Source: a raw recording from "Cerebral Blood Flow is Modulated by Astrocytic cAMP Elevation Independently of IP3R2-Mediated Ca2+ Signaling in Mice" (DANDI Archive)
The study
The authors ask whether raising cAMP in mouse cortical astrocytes changes blood vessel diameter, and whether this needs calcium release through the IP3 receptor type 2 (IP3R2). bPAC, a bacterial enzyme that makes cAMP under blue light, is expressed in astrocytes by AAV. IP3R2 knockouts, startle and whisker stimulation serve as comparisons.

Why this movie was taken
It is one of many recordings of astrocyte cAMP after light activation of bPAC in wild-type and knockout mice; this one was not chosen for what it shows. It is an awake male IP3R2 wild-type mouse, 15 weeks old, with somatosensory cortex seen from above by one-photon macroscope. Pink Flamindo in astrocytes is brighter when cAMP is higher; vessels are dark and single cells are not resolved. Left: fluorescence at fixed contrast. Right: smoothed change from the first 18 s (mid-grey none, white brighter, black dimmer; ±12%). The clip runs 0 to 119.2 s, 150 frames 0.8 s apart, each averaging four raw frames. Blue light is on from 18.9 to 19.9 s; its leak into the camera gives an even flash. Blood volume, movement and bleaching also alter brightness; motion and bleaching are uncorrected. Scale and orientation are not known.

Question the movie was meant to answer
Does the astrocyte cAMP signal change after the blue-light pulse, and if so when, where and for how long?

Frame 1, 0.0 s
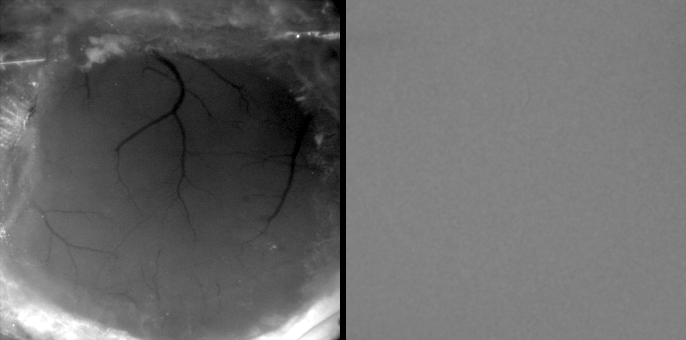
The tissue is the somatosensory cortex of an awake mouse, where astrocytes fill the space between neurons and wrap vessels with their endfeet. Astrocytes normally raise cAMP when receptors coupled to Gs, such as those for noradrenaline or adenosine, activate adenylyl cyclase, and phosphodiesterases break it down again. Here bPAC bypasses the receptors: blue light should make it produce cAMP directly inside astrocytes, and Pink Flamindo in the same cells should brighten as cAMP rises. This animal has intact IP3R2, so its astrocytes can still release calcium from internal stores, and it can serve as the reference for the knockouts.

At this point no pulse has been given, and the astrocytes are at resting cAMP. The change map is almost uniformly mid-grey, so no region stands out from the baseline average, though cAMP itself is not zero and the map cannot give its absolute level. The diffuse glow across the window is the pooled signal of many astrocytes plus background, while surface vessels branch across it as dark trunks because blood carries no sensor and haemoglobin absorbs light. Those vessels matter later: if they dilate, extra blood could dim the signal and hide part of a cAMP rise. The very bright rim lies outside the clear cortex and probably reflects window edge or surrounding tissue, not astrocyte cAMP.

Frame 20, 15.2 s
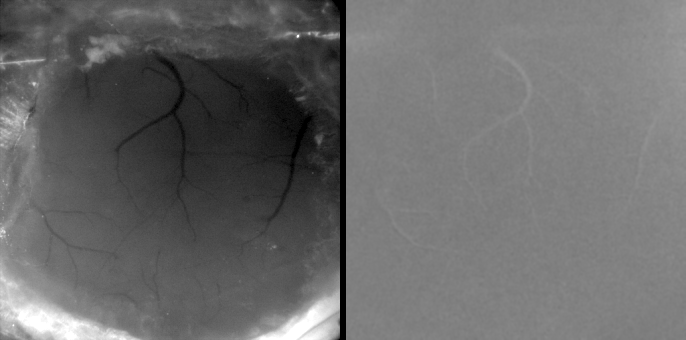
The resting cortex stays steady for about the first 10 s, and then the brain moves spontaneously, before any blue light and so without bPAC activation. At 12.8 s a faint lightening appears toward the top and upper right of the map. By 15.2 s the main branching trunk, the vessel near the window's side and several finer branches are all slightly lighter than baseline, by about 0.4% relative to the tissue beside them, while the astrocyte-filled tissue has barely changed.

Blood carries no sensor, so this vessel-shaped pattern is not good evidence of a cAMP rise. From 13.6 to 16.0 s the whole cortex sits very slightly to one side of its resting place while the surrounding rim hardly moves, and fine vessels lose about a tenth of their contrast, also far less so in the rim. The vessels do not measurably narrow. Movement of the brain inside the skull, with a slight loss of focus, therefore explains the lightening best. The mouse probably stirred or became aroused, although behaviour is not shown, and a small loss of blood from the vessels could add to it. Astrocyte cAMP shows no clear pre-pulse rise.

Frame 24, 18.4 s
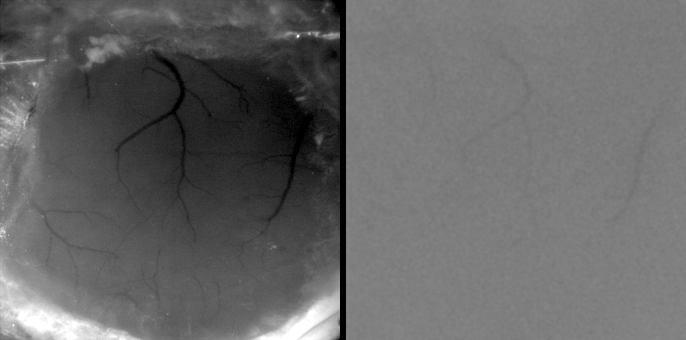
The brain settles back toward its resting place, still without bPAC activation, and the vessels reverse their earlier change. Their lightening fades by 16.8 s, faint darkening follows at 17.6 s, and by 18.4 s the main branching trunk and especially the large vessel near the side are 0.2–0.4% darker than the tissue beside them. By 17.6 s most of the sideways shift has gone and the fine vessels are as sharp as before, so movement alone does not account for vessels darker than at rest. More haemoglobin in them would, perhaps through a small dilation that follows arousal or movement: in other awake, head-fixed mice, locomotion dilates cortical arteries (PMC7556878). Vessel width does not change beyond measurement noise here, so that remains a guess, and a slightly better focus than at rest is an alternative.

The tissue between the vessels dims evenly by about 0.3%, no more than it wavers at rest, so astrocyte cAMP shows no convincing change. The blue pulse will therefore arrive while the vessels are already darkening, and darkening along them just afterwards cannot be credited to bPAC alone.

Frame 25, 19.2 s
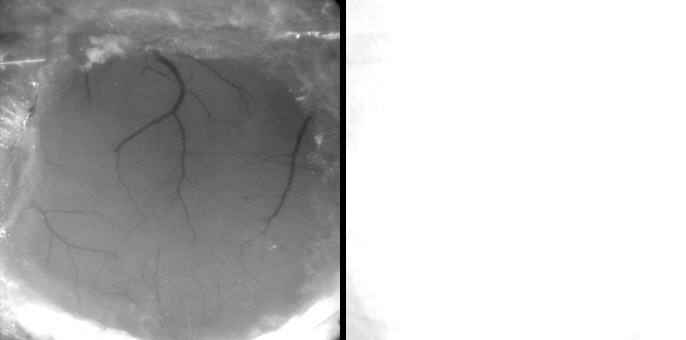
The blue pulse has begun, so bPAC in the astrocytes is probably switching on now. Its flavin-binding domain absorbs the light and releases its cyclase domain to turn ATP into cAMP. In hippocampal neurons, currents gated by bPAC's cAMP peaked about 1.2 s after a 50 ms flash and took a further 10 s to halve (PMC8522238), so a one-second pulse can raise cAMP well beyond itself, with phosphodiesterases opposing it.

This frame cannot show whether cAMP has started to rise. Brightness jumps by about 17% within one frame across the whole cortex, the rim and even the blood-filled vessels, which carry no sensor, and the change map saturates almost everywhere. That pattern is blue light leaking into the camera, not Pink Flamindo. The vessels gain roughly a tenth less light than the tissue beside them, probably because haemoglobin absorbs it; they look paler only because light has been added everywhere, so this is no evidence of constriction. Any astrocyte response must be judged after the light ends.

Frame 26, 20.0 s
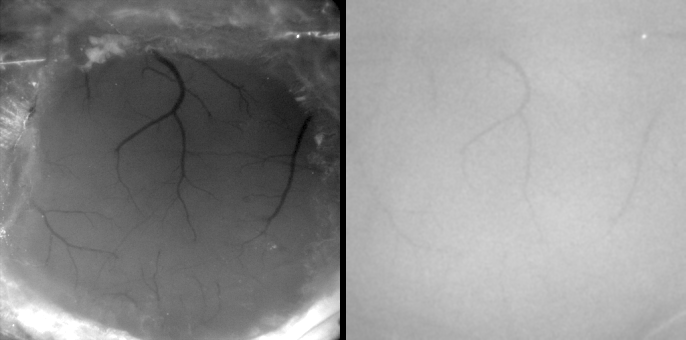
The astrocytes may already be raising cAMP, but most of what shows here is probably still blue light. The pulse has nominally ended, yet the cortex is about 6% brighter than baseline and the rim, where few labelled astrocytes are expected, is up by 4–5%. Each picture averages 0.8 s, so the tail of a pulse that ends at about 19.9 s can be mixed into this one, and a small part of a flash that lifted the cortex by some 17% would be enough.

The vessels brighten less than the tissue around them. The flash itself had that signature, because blood absorbs the blue light, so it favours neither a gain in sensor fluorescence nor extra blood. A direct effect of blue light on the sensor is the other optical possibility: some mApple-based sensors brighten for hundreds of milliseconds after blue light (PMC11095934), and Pink Flamindo is built from mApple, although in HeLa cells without bPAC blue light caused little increase (PMC5544736). An optical artefact should be gone within a second or so, whereas bPAC activity should hold or build the signal.

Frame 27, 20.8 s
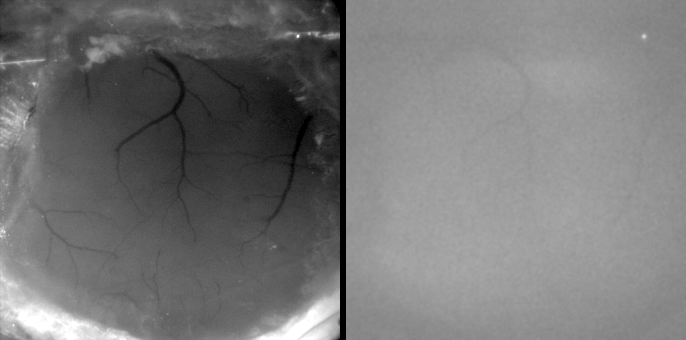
The astrocytes have probably not lost cAMP here; what disappears is the tail of the blue light. The cortex falls from roughly 6% to 2.6% above baseline within 0.8 s. The part that is lost has the shape of the flash itself, at about a fifth of its strength: it is present out to the rim and weaker in the vessels. Leaked light caught in the previous picture explains that. Phosphodiesterases would be unlikely to clear cAMP so fast while bPAC is probably still active.

What remains looks different and is the first plausible sign of a cAMP rise. It is strongest in the clear cortex, where labelled astrocytes lie, and fades toward the rim, which is up by only about 1.4%. The rim's share may be scattered sensor light or a shift of the whole picture. A slightly brighter patch has appeared beside the upper trunk, and the lower cortex gains a little more than the upper; sensor or bPAC expression, light dose or background could each produce such unevenness. The vessels stay a little darker than the tissue, as unlabelled blood should when its surroundings brighten.

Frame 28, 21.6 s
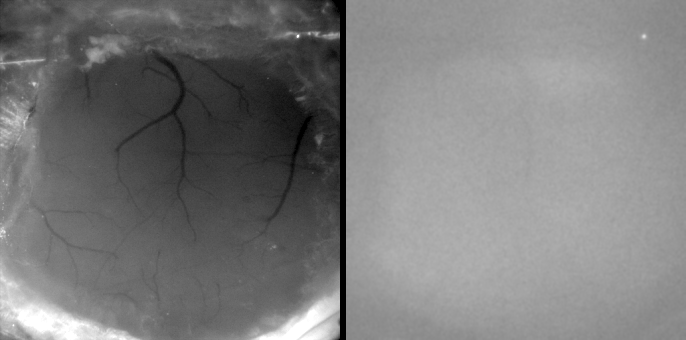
The astrocytes are probably accumulating cAMP, though only part of this step belongs to them. The signal across the cortex rises from 2.6% to 3.4% above baseline in 0.8 s. The rim rises too, by about half a percent, and the added brightness is nearly the same in dark and bright parts of the picture, which a change in sensor fluorescence would not produce. Most of the step is therefore probably a small shift of the whole recording, such as stray light or camera offset, of the kind that also makes the resting signal waver.

The excess of the cortex over the rim still grows, from about 1.2% to 1.5%, so the window stands out a little more as a broad, brighter area. bPAC that stays active after the light, outpacing phosphodiesterases, would produce such a widespread gain where labelled astrocytes lie.

The trunk and side vessel are faint in the map, and their contrast with the tissue is almost unchanged. No dilation is evident yet. The patch beside the upper trunk persists and brightens along with its surroundings.

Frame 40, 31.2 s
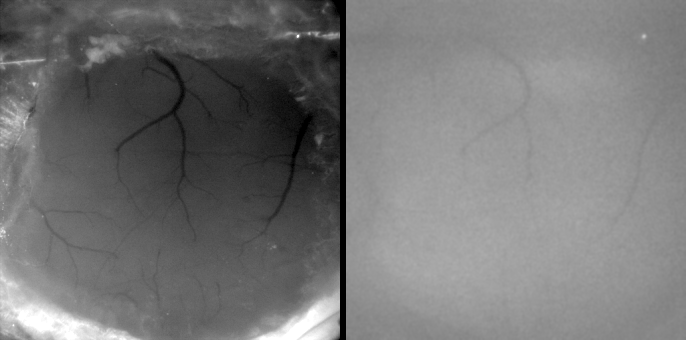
The astrocytes probably hold a raised cAMP level. For more than 11 s after the light the cortex stays roughly 3–3.5% above baseline, and although it reads 2.6% at 31.2 s, the rim dips with it. The excess of cortex over rim is steady at about 1.6%. Continued bPAC synthesis roughly balanced by phosphodiesterases would hold such a plateau. Leaked light has gone, and direct effects of blue light on related sensors last only hundreds of milliseconds (PMC11095934), so a slow optical effect is unlikely, though not excluded. These percentages include background light, so the sensor itself may have changed more. The patch beside the upper trunk persists without spreading.

The vessels are on average darker relative to the tissue than before the pulse, as expected when labelled tissue brightens around unlabelled blood. On top of that they fluctuate: the trunk and side vessel lag behind at 23.2 s, nearly blend in by 28.0–29.6 s and darken again at 31.2 s. The brain hardly shifts sideways in this period, so blood volume or small focus changes are likelier causes. The trunk keeps its width and its branches change by no more than about 2%, so no clear dilation accompanies the plateau.

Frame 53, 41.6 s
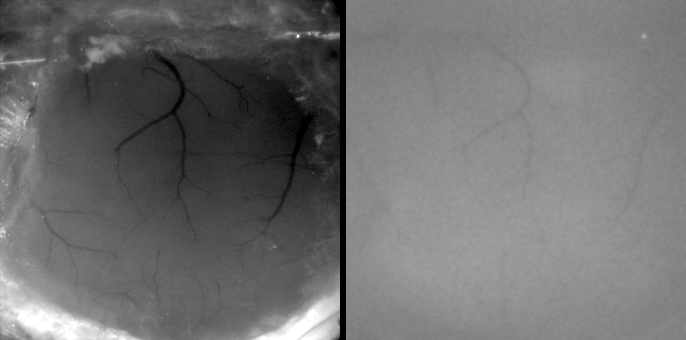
The astrocytes probably still hold most of their raised cAMP, and clearance by phosphodiesterases has at most begun. The cortex falls from about 3% above baseline at 36.8–37.6 s to about 1.6% at 41.6 s, but the rim falls by almost as much, about 1.2%. Part of this comes in one step at 38.4 s, when the whole picture, rim included, loses the same amount of light within 0.8 s; that is too fast and too even for cAMP breakdown and is probably a shift of the recording. The excess of cortex over rim slips only from roughly 1.7% to 1.4–1.6%.

The upper cortex comes closest to baseline, at about 0.9%, while the lower cortex stays near 2%, and the patch beside the trunk is still visible. The vessels keep swinging: the trunk and side vessel blend into the tissue at 36.8–37.6 s, then darken again at 40.0–41.6 s. The brain shows no sideways shift, so returning blood or a small change of focus could explain this and could add to the late dimming.

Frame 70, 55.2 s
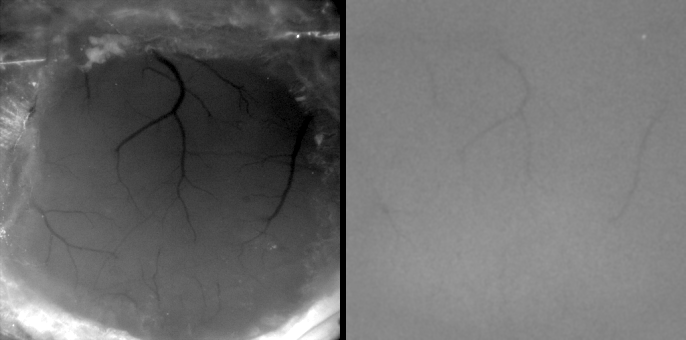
The astrocytes are now probably clearing cAMP, with phosphodiesterases removing what bPAC made as the enzyme returns to its dark state. This is the first interval in which the cortex clearly loses ground to its surroundings: its excess over the rim falls from about 1.5% to 0.8%, passing half of its plateau value near 50 s, some 30 s after the light. By 55.2 s the upper cortex is close to baseline while the lower part remains about 1.5% above it. The patch beside the trunk has largely dissolved into its surroundings. Blood volume and movement blur the exact time course.

The brain also moves. The trunk and side vessel turn lighter at 50.4–52.0 s and are darker again by 53.6–55.2 s. As before the pulse, the cortex slips slightly sideways at 50.4 s, the rim moves much less, fine vessels lose contrast and then everything returns. The tissue does not brighten with the vessels, so this is not a second cAMP rise, and brain movement with slight defocus explains it better than narrowing of the vessels. Refilling may still contribute to the later darkening.

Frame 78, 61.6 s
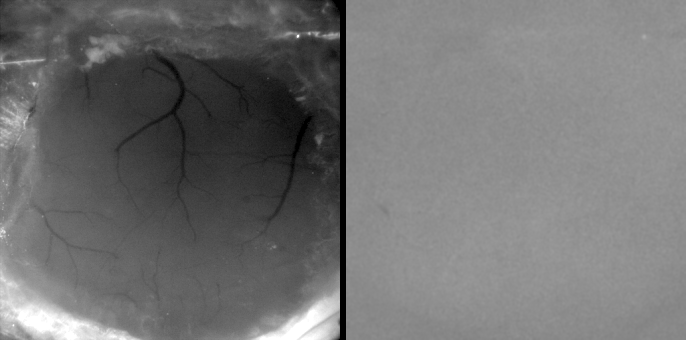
The astrocytes probably continue to lose cAMP even though the picture brightens. The upper cortex stays low until about 59.2 s, then the whole cortex gains roughly 1% within about two seconds, so that by 61.6 s the upper part nearly matches the lower. The upper rim, where few labelled astrocytes are expected, gains just as much. The excess of cortex over rim keeps shrinking, from about 0.8% at 55.2 s to 0.3% or less, so the brightening is not a renewed cAMP rise, more than 40 s after the light.

The vessels change with it: the trunk and side vessel fade into the tissue by 57.6 s, darken faintly at 59.2 s, and at 60.8 s are marginally lighter than their surroundings. At that moment the cortex again shifts slightly sideways and loses a little sharpness, so brain movement explains the pale vessels and probably part of the uneven brightening in the upper field. A shift of the whole recording, or altered blood volume, could supply the rest.

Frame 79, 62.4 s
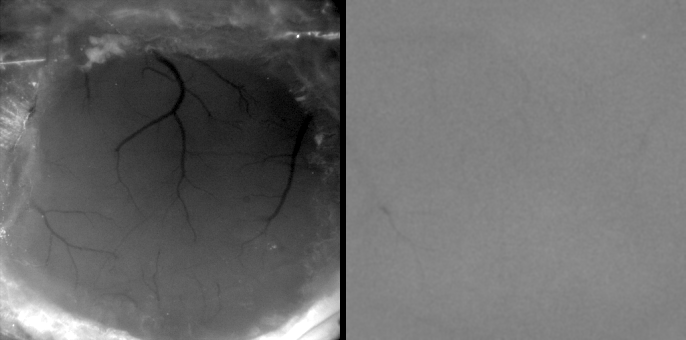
Nothing in the astrocytes needs to have changed in this step: the whole picture dims at once. Brightness falls by about 1.1% within 0.8 s, and the loss of light is nearly the same in dark cortex, bright cortex and rim. Phosphodiesterases acting in labelled astrocytes, or blood returning to vessels, would dim some places much more than others, and the brain hardly moves between these two moments. A change in stray light, illumination or camera offset is therefore the likeliest cause, though the movie does not show which.

The drop leaves the upper cortex near baseline and the lower cortex about 0.7% above it. The excess of cortex over rim is only about 0.2%, much as it was 0.8 s earlier, so little of the cAMP signal is left. The trunk, the side vessel and the branching vessel at the opposite edge become faintly darker than their surroundings, by 0.2% or so. The fine vessels are sharper again after the brief movement at 60.8 s, which could explain that small part of the change.

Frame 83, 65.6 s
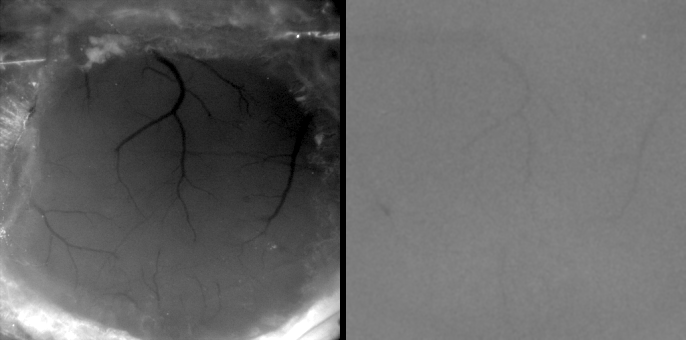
The cortical vessels are probably refilling or coming back into focus, and astrocyte cAMP shows no new change. The trunk and side vessel are barely visible at 63.2 s, darken along their lengths by 64.0 s, are clearest at 64.8 s and stay dark at 65.6 s. The brain does not shift sideways meanwhile, and a build-up over one to two seconds suits haemoglobin returning to the vessels, although their width does not change measurably. The branching vessel at the opposite edge varies too little to add evidence; one small dark spot persists on it.

The tissue between the vessels sinks by about 0.7% from 62.4 to 65.6 s and the rim sinks with it, leaving the upper cortex about 0.6% below baseline and the lower cortex at it. A fall shared by cortex and rim cannot be credited to phosphodiesterases. The excess of cortex over rim is now about 0.1%, compared with some 1.6% soon after the pulse, so the cAMP rise driven by bPAC has faded to within the noise.

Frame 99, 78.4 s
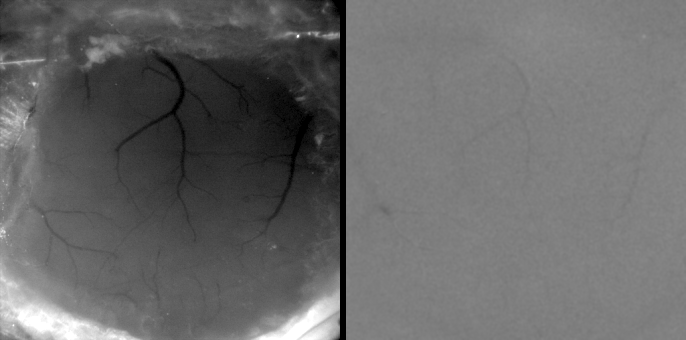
The brain moves again, the largest shift so far, more than 50 s after the light. The trunk and side vessel stay faintly dark until about 70.4 s, turn lighter than the tissue by 72.0 s and most strongly at 73.6 s, and are faintly dark again by 76.8–78.4 s. The cortex slips sideways from 72.0 s, furthest at 72.8 s, while the rim moves much less and fine vessels lose contrast; the upper corner near the side vessel brightens with them. This repeats the sequence seen before the pulse, so bPAC is not needed to explain it. At 78.4 s the cortex has not fully returned to its starting place.

The tissue is about 0.3% brighter at 78.4 s than at 65.6 s, and about 0.6% in the upper cortex, but the upper rim gains nearly 0.4% as well, so astrocyte cAMP has not clearly changed. Arousal could release noradrenaline and raise astrocyte cAMP through β-adrenergic receptors, but in other awake mice ten-second air puffs raised astrocyte calcium without a detectable Pink Flamindo change (PMC6981284), and behaviour is not shown here.

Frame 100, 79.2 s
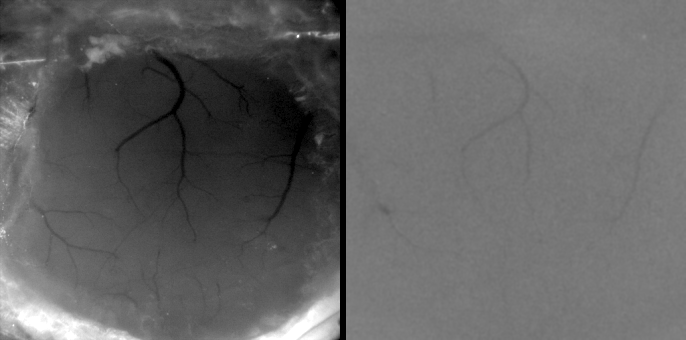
The whole picture dims again within 0.8 s, and again the astrocytes need not be involved. Brightness falls by about 0.8%, and the loss of light is almost the same in dark cortex, bright cortex and rim, leaving the tissue about 0.9% below baseline. cAMP breakdown would be confined to labelled tissue and slower, and the brain moves very little in this step. A change in stray light, illumination or camera offset fits best, as for the drop at 62.4 s.

The vessels do darken a little more in the same step: the trunk and its branches most, the side vessel less, the branching vessel at the opposite edge hardly beyond noise. Fine vessels are slightly sharper, so settling focus after the movement, or a little returning blood, could add this local part. Being below baseline does not mean that cAMP is below rest, because the rim has fallen too.

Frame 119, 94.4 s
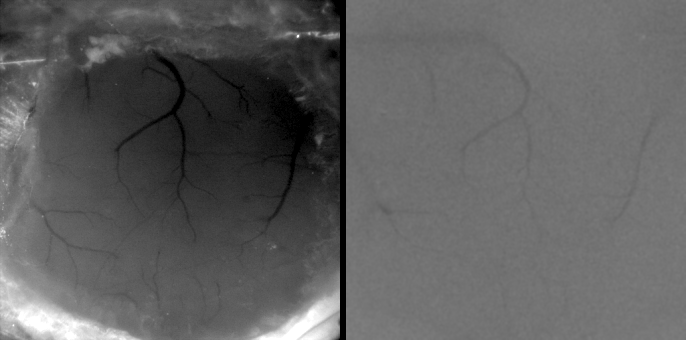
The brain shifts once more, more than a minute after bPAC's light, and the vessels follow with another pale-then-dark swing. The trunk and side vessel nearly blend into the tissue by 84.0 s, darken slightly at 86.4–88.0 s, and become marginally lighter at 90.4–92.0 s, just as the cortex slips sideways relative to the rim. By 94.4 s both are clearly darker than before the pulse, by about 0.4% relative to the tissue. The brain has then mostly settled, so returning blood may contribute to the darkening, perhaps as vessels dilate after a bout of movement or arousal, which is not shown.

Astrocyte cAMP shows no separate late response. The tissue brightens faintly around the pale phase, then falls by about 0.8% from 92.0 s to roughly 1.4% below baseline, and the upper rim falls at least as much. A decline shared by cortex and rim points to the recording as a whole rather than to astrocytes. A dark band also lies along the upper edge of the clear cortex and seems to join the trunk; whether it is a vessel hidden under tissue or an optical edge is not clear. The small spot on the opposite branching vessel remains, fainter while the vessel is pale.

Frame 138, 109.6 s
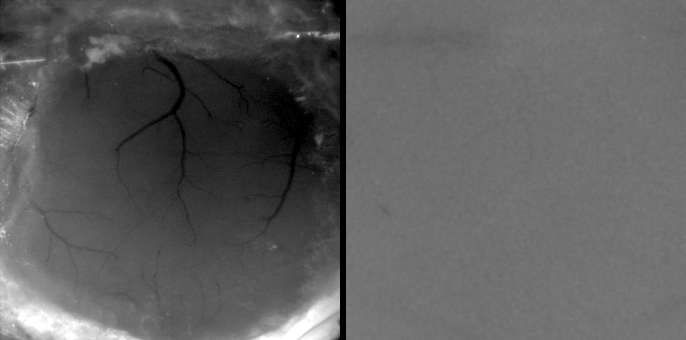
Astrocyte cAMP shows no new change 75–90 s after the light, while the vessels keep fluctuating over a few seconds. The trunk and side vessel fade by 96.8 s, blend into the tissue by 99.2 s, darken again at 102.4 s, then weaken unevenly: the side vessel is faint at 104.0–104.8 s, returns at 107.2 s and is lost again by 109.6 s. The brain makes no further clear sideways movement, so small changes in blood volume or focus would explain this.

The tissue stays about 1.5% below baseline with little net change, and the rim is equally low. Cortex and rim no longer differ, so no cAMP rise remains that this recording can resolve. Because the deficit is shared by the whole picture, a drift in light or camera level probably explains it better than blood, or than bleaching confined to the sensor.

The dark band at the upper edge of the cortex persists even when the trunk vanishes, which weakens my suggestion that it is a vessel; a slow optical change there is as likely. The spot on the opposite vessel fades at 99.2 s, when that vessel turns lighter, and then returns.

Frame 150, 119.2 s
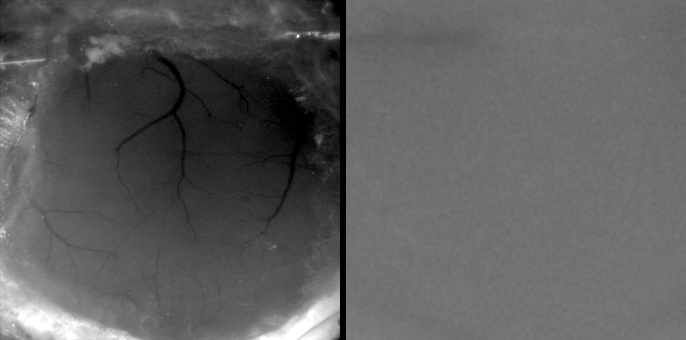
The astrocytes end the recording with no detectable cAMP elevation, almost 100 s after the light. The tissue stays about 1.5% below its pre-pulse brightness without a clear trend, and so does the rim. The trunk and side vessel darken together once more at 114.4 s, then largely fade by 116.0–117.6 s, another brief change in blood volume or focus. The brain is back at its starting place and the spot on the opposite vessel is almost gone at 119.2 s.

Over the whole movie, the likeliest astrocyte response is a small, widespread rise that is visible within about a second of the light's end, holds near 3% in the cortex, roughly 1.6% more than in the rim, until about 40 s, and is half gone near 50 s. By about 61–65 s it cannot be told from the rim. bPAC synthesis followed by phosphodiesterase clearance would explain it, but proof needs a bPAC-free control. The only local feature was a slightly brighter patch beside the upper trunk that faded with the rest. No sustained dilation was evident: the branches of the trunk end within about 2% of their starting width.

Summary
BPAC makes cAMP in astrocytes under blue light, phosphodiesterases remove it, and Pink Flamindo reports the balance as pooled tissue fluorescence. Before the pulse the tissue was nearly steady, but the brain shifted slightly at 13.6–16.0 s, with pale vessels that had turned darker by 18.4 s. The flash dominated 19.2 s, and its tail, averaged into the next picture, explains most of the 6% still present at 20.0 s. From 20.8 s a different pattern remained, strongest in the clear cortex and weaker in the rim. The cortex stayed roughly 2.5–3.5% above baseline until about 38 s, and its excess over the rim, about 1.6%, held until about 40 s, was half gone near 50 s and had vanished into the noise by 61–65 s. bPAC synthesis followed by cAMP breakdown would explain this. The brain shifted again at 50.4, 60.8, 72.8 and 90.4 s, each time with pale vessels. Abrupt dimming at 38.4, 62.4 and 79.2 s was even over the whole picture, rim included, and was probably a change in light or camera level. No later cAMP rise or sustained dilation was evident. Cortex and rim both ended about 1.5% below baseline, so cAMP need not be below rest.

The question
Probably yes. A small rise follows the pulse: it is readable from 20.8 s, within about a second of the light's end, holds until about 40 s and fades by 61–65 s. Its true onset is hidden by the flash. It is spread across the clear cortex, slightly stronger in a patch beside the upper trunk, and the lower cortex stays brighter at 41.6–55.2 s. The frames from 21.6 to 40.0 s support it best; 20.0 s is unreliable. Direct blue-light effects on related sensors last only hundreds of milliseconds (PMC11095934), and in HeLa cells without bPAC blue light caused little Pink Flamindo increase (PMC5544736), so a slow light artefact is unlikely, but no bPAC-free control is available here. The rim may carry scattered sensor light, so the excess over it underestimates the response, and background light makes all the percentages too small. Whole-picture steps of about 1% blur the end time. This one wild-type animal cannot test the need for IP3R2, although a knockout recording from the same dataset shows a rise of similar time course.

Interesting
First, the vessels turn pale and then dark repeatedly, before the pulse and long after it (12.8–18.4, 49.6–55.2, 71.2–76.8 and 90.4–94.4 s). Each pale phase comes with a slight sideways shift of the cortex and a loss of fine contrast, so I am fairly confident that the brain moves. Whether vessels then fill or dilate with arousal is uncertain. Pupil and movement recordings, with motion-corrected diameter measurements, would test this.

Second, the lower cortex keeps its signal longer than the upper cortex, as at 55.2 s, and another recording from this mouse does the same. Regional bPAC expression, light dose or phosphodiesterase activity could differ, but blood or focus may explain it; my confidence in a biological cause is low. Expression maps, phosphodiesterase inhibition and a cAMP-insensitive sensor would help.

Third, the patch beside the upper trunk is about 0.6–1% brighter than the tissue on either side until about 40–45 s. It reappears in the same place in another recording from this mouse, so it is a property of the tissue or window rather than chance. Denser expression of bPAC or sensor, or less background light, are the simplest explanations; a true local difference in cAMP is possible. Histology of both proteins and a saturating cAMP stimulus would separate them.

